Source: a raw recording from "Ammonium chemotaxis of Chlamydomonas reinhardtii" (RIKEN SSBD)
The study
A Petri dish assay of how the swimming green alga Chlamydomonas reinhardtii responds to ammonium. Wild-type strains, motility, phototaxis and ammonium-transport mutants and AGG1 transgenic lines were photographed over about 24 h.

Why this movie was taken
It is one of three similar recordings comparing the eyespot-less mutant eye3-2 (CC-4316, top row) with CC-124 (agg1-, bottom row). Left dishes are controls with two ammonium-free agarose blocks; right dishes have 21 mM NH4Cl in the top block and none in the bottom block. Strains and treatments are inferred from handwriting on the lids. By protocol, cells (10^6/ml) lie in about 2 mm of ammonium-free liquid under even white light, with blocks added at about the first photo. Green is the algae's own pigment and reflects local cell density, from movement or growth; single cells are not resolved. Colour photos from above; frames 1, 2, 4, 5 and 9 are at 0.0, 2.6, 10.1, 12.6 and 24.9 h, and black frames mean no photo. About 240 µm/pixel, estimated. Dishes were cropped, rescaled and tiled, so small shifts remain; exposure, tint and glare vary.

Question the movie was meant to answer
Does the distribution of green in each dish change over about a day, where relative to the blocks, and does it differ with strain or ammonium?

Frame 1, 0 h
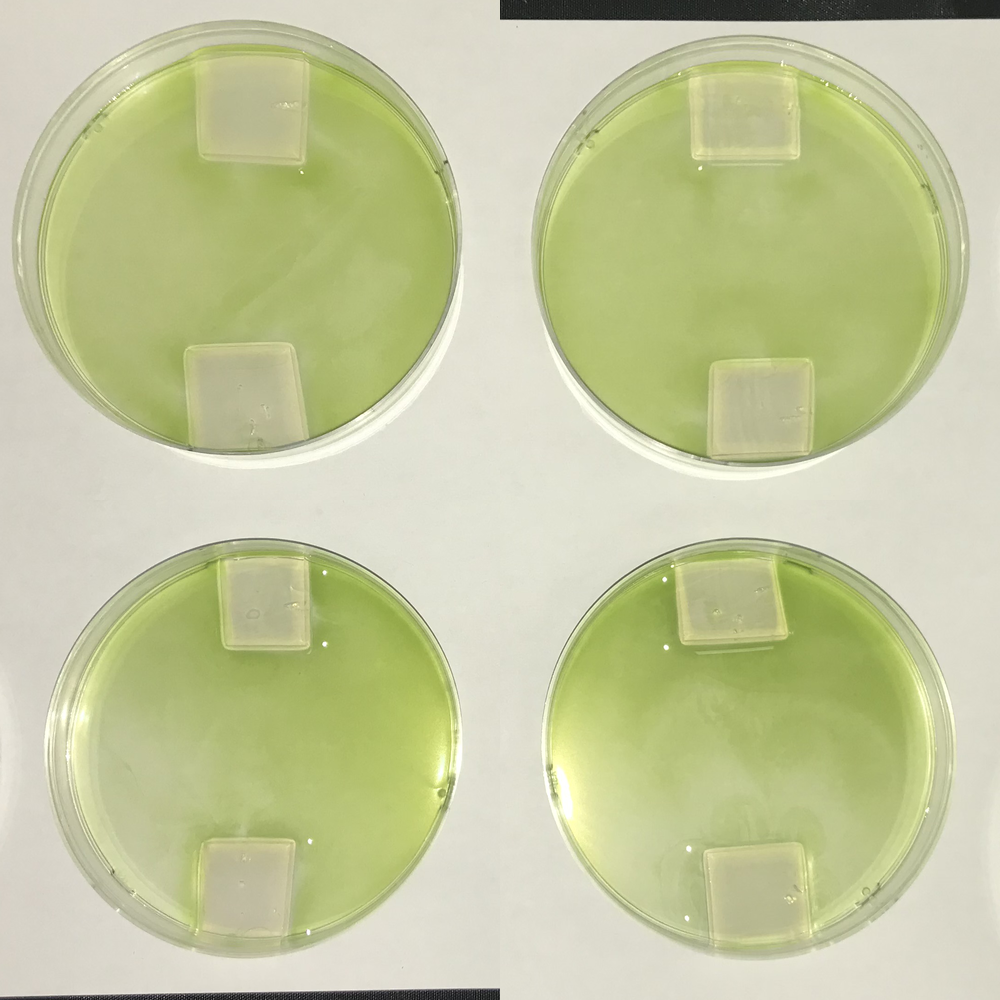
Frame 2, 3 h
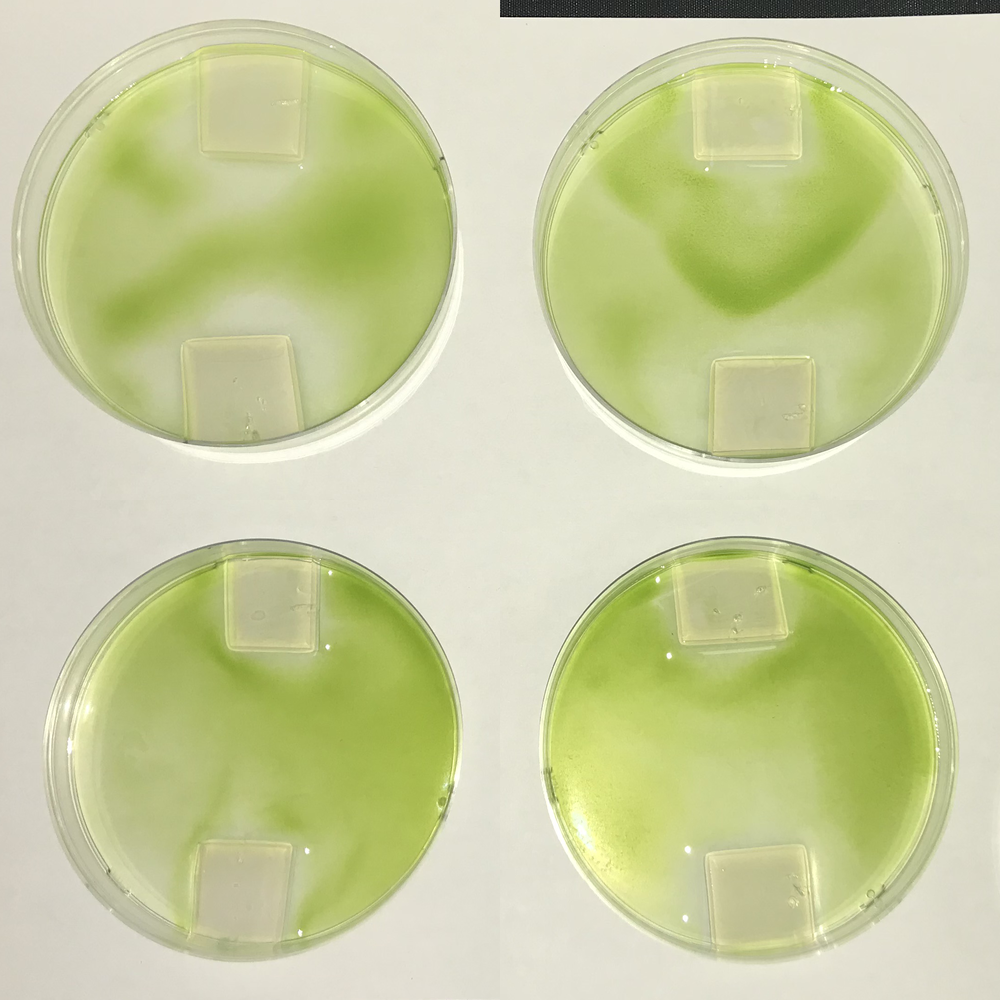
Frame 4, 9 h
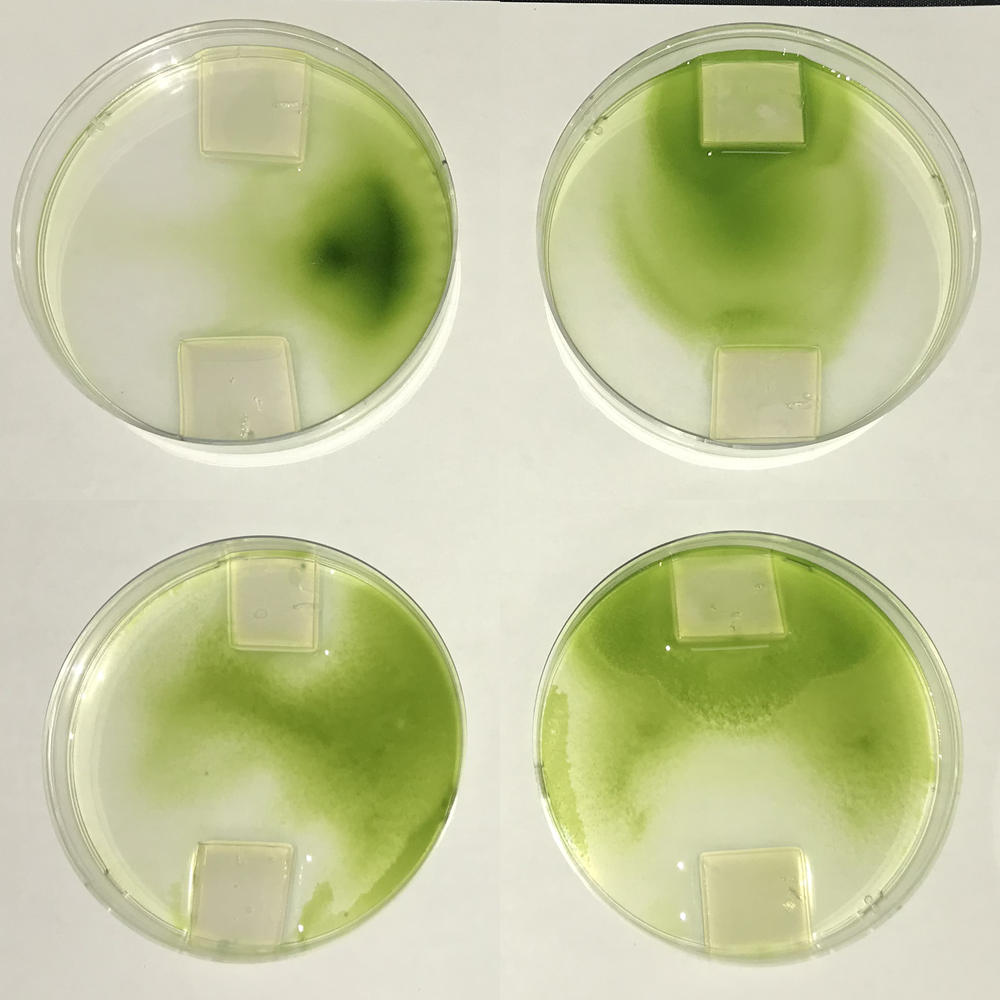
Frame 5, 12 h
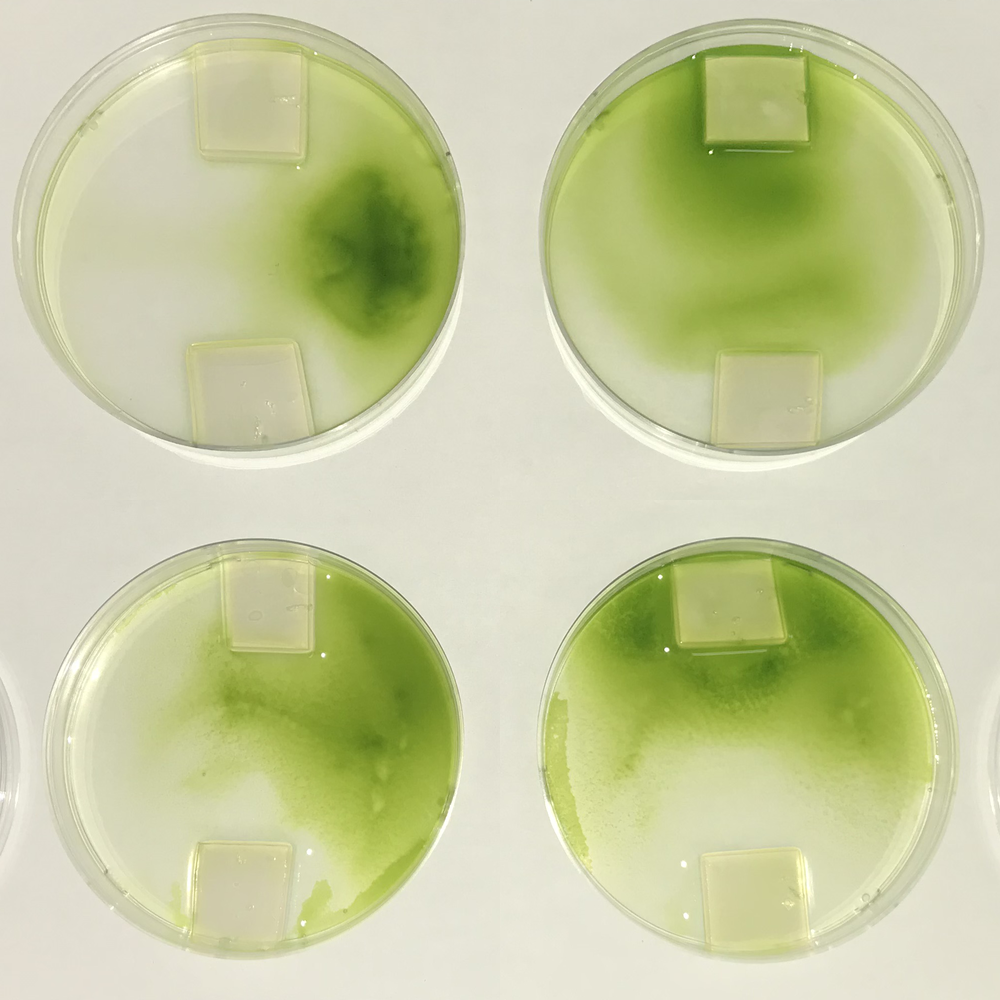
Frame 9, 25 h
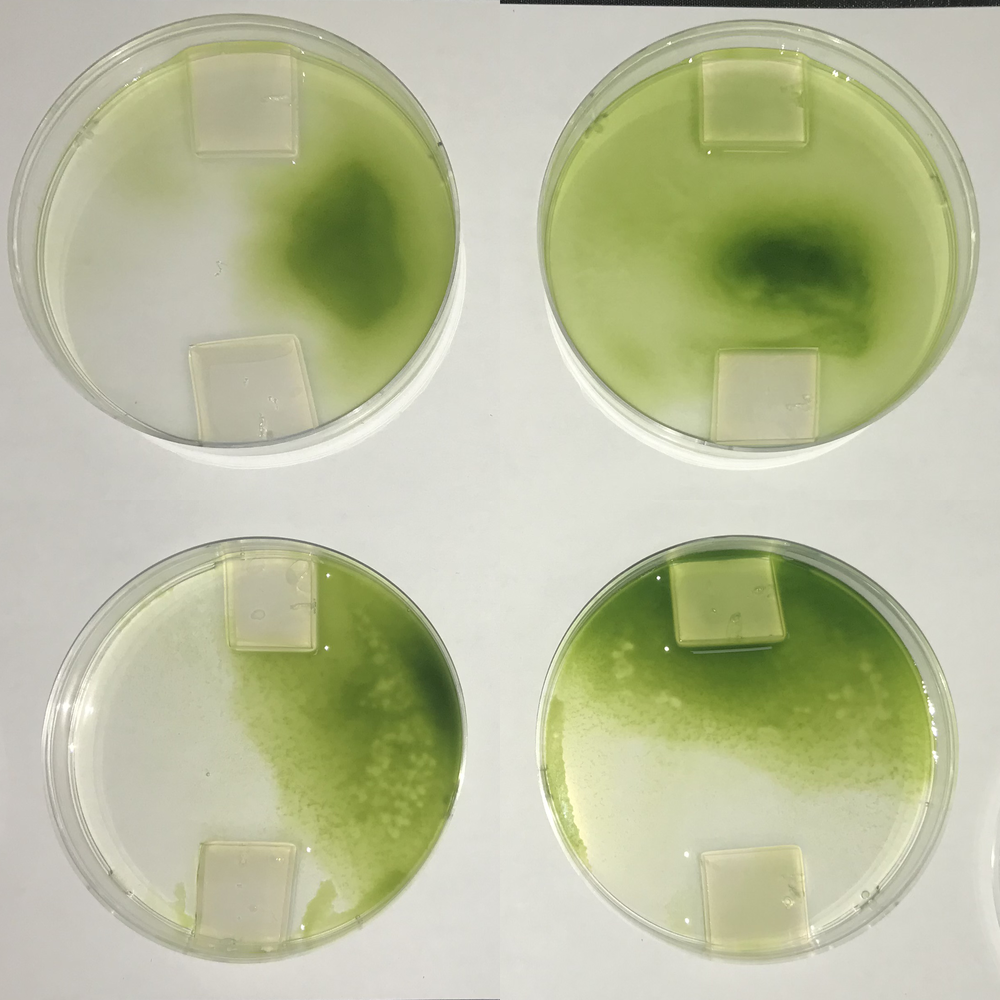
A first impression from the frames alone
Eye3-2 cells released from ammonium regather near mid-dish, not at the side wall used by their control. Seen: between 12.6 and 25 h the dense core at the ammonium block disappears. A compact, streaky patch lies between the blocks, close to dish centre and only slightly toward the control's drift side. The control patch stays beside the side wall. If the gradient had simply faded and a shared light or flow bias had taken over, the released cells should have moved to that wall. Inference: ammonium exposure may have lastingly changed the cells' steering, motility or nitrogen state, for example by weakening their directional light response. Alternatives are that a weak gradient, slow flow or bioconvection still holds them centrally, or that the patch was caught on its way to the wall.

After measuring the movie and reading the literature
Eyespot-less algae lose ammonium bias, gather mid-dish
In 3 of 3 dishes, algae lacking an eyespot first favoured an ammonium block but no longer did after a day, when their densest patch lay nearer mid-dish than in the ammonium-free dish; whether ammonium or dish position sets that place could not be tested.

The test that would decide the cause, swapping or rotating the dishes, cannot be run here: the control is the left dish and ammonium the right dish in 3 of 3 movies, and no swapped dish is offered.

What is seen: in the main movie the dense eye3-2 core at the ammonium block at 10-12.6 h is replaced by a patch just below mid-dish at 24.9 h, 0.21 dish radii right of centre; the control core is at 0.48. At about 24 h the patch is nearer centre than the control in 3 of 3 movies (0.21, 0.36, 0.20 vs 0.48, 0.54, 0.56), even after shifting the outlines by 15 px. Source-to-sink density falls from 1.6-2.1 at 11-12.6 h to 0.57-0.88 in 3 of 3; CC-124 keeps its source bias in 3 of 3.

What narrows it: density at the source clearly fell in absolute terms only in the main movie; in one replicate it rose slightly. Part of the falling ratio therefore reflects patch and growth near the sink. In the patch-free left half some source excess remains in 3 of 3. One replicate patch at 11.9 h was almost where its control was (0.43 vs 0.50), and its cells leaned left at 5.1 h. The control patch lies beside, not on, the wall. In 2 of 2 replicates the patch did not go wallward over the next 12 h, against the "in transit" reading.

These are single overhead photos, cropped and rescaled. Projection hides depth, so surface and floor layers are not separated; tile shifts and compressed dark cores affect exact values, but not the left-right ordering. Five photos in 24 h do not show the route.

Inference: a transient ammonium response, then regathering under a residual light, flow or crowding cue, with dish position, leftover ammonium pull and growth setting the place. The paper says uneven light strongly biases cells, and rings and streamers suggest flow or crowding. A lasting change in steering is possible but untested, about 10-12%.

Nearest known work is the source paper PMC10319813, opened: it calls eye3-2 normal after 6 h and describes central collection before source arrival in other strains. The text read does not describe loss of source bias in eye3-2. Supplementary Fig. S7 was not visible and may plot it. What is left is a repeatable late-time qualification for eye3-2 in these three movies, not a mechanism.

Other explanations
1. Lasting change in steering, motility or nitrogen state, about 12%. For: weaker right bias than control at 24 h in 3 of 3. Against: 8_24 at 11.9 h lies almost where its control does (0.43 vs 0.50), and its right/left ratio was 4.17; treatment and dish side confounded in 3 of 3. Deciding test not possible here.
2. Residual ammonium pull opposing a rightward cue, as the main cause, about 15%. For: source excess in the patch-free left half, 3 of 3; the paper's dye and model give a gradient for up to 24 h. Against: patches are slightly on the sink side in 3 of 3, so ammonium alone does not hold them.
3. Convection or crowding as the main holder (bioconvection, self-shading, clumping), about 14%. For: discs at 11-12 h become rings, holes and streamers in 2 of 2 replicates; main is streaky. Against: does not explain the initial source bias or the repeated right side. No flow measured.
4. In transit to the wall, under 3%: no wallward movement in 2 of 2 replicates; in main only one photo shows the patch, so main alone cannot exclude it.
5. Growth in place without movement, under 3% as the sole cause: source core vanishes in main (1 of 1 with such a core). In the replicates growth may carry much of the falling ratio.
6. Crop, tint, projection or exposure artefact, under 1% for the ordering.
Strain and treatment identities are inferred from lid handwriting.

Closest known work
Nearest: PMC10319813 (opened, source). Same assay, strain and movies; eye3-2 reported as positive; central collection precedes source arrival in other strains. Left as new, relative to the text read: in eye3-2 the source bias is gone by 24 h and the densest patch is mid-dish afterwards (3 of 3). S7 unseen.
PMC11621555 (opened, passages): lane assay, CC-125 accumulation slope peaks near 6 h, phototaxis-defective strains normal; no regathering in passages read.
PMC7619489 (opened, passages): eyeless mutants can show reversed phototaxis by lensing; supports possible residual light steering in eye3-2; no ammonium.
PMC5471259 (opened, passages): phototactic response fades in tens of seconds; different cue and time.
PMC7960630 (opened, passages): bacterial chemokinesis can drift cells down-gradient; analogy only.
PMC4844308 (opening of abstract only): gametes lose nitrite chemotaxis. PMC4823988, PMC13014229 (openings only): Chlamydomonas patches or light-triggered bioconvection.

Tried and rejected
First wording 'most cells leave the source' was dropped: absolute source OD clearly fell in 1 of 3 only. An automatic outline gave a poor fit for one CC-124 dish and was replaced by a fixed outline per row. Early left/right ratios as a test of dish-position bias are inconclusive because glare gives CC-124 1.1-2.1 at 0 h; glare also makes CC-124 source/sink 1.7-2.2 at 0 h in the two dishes printed, so its rise, not its absolute value, counts. A check output was cut off before the later CC-124 replicates; those values come from a check. Searches found no matching report.

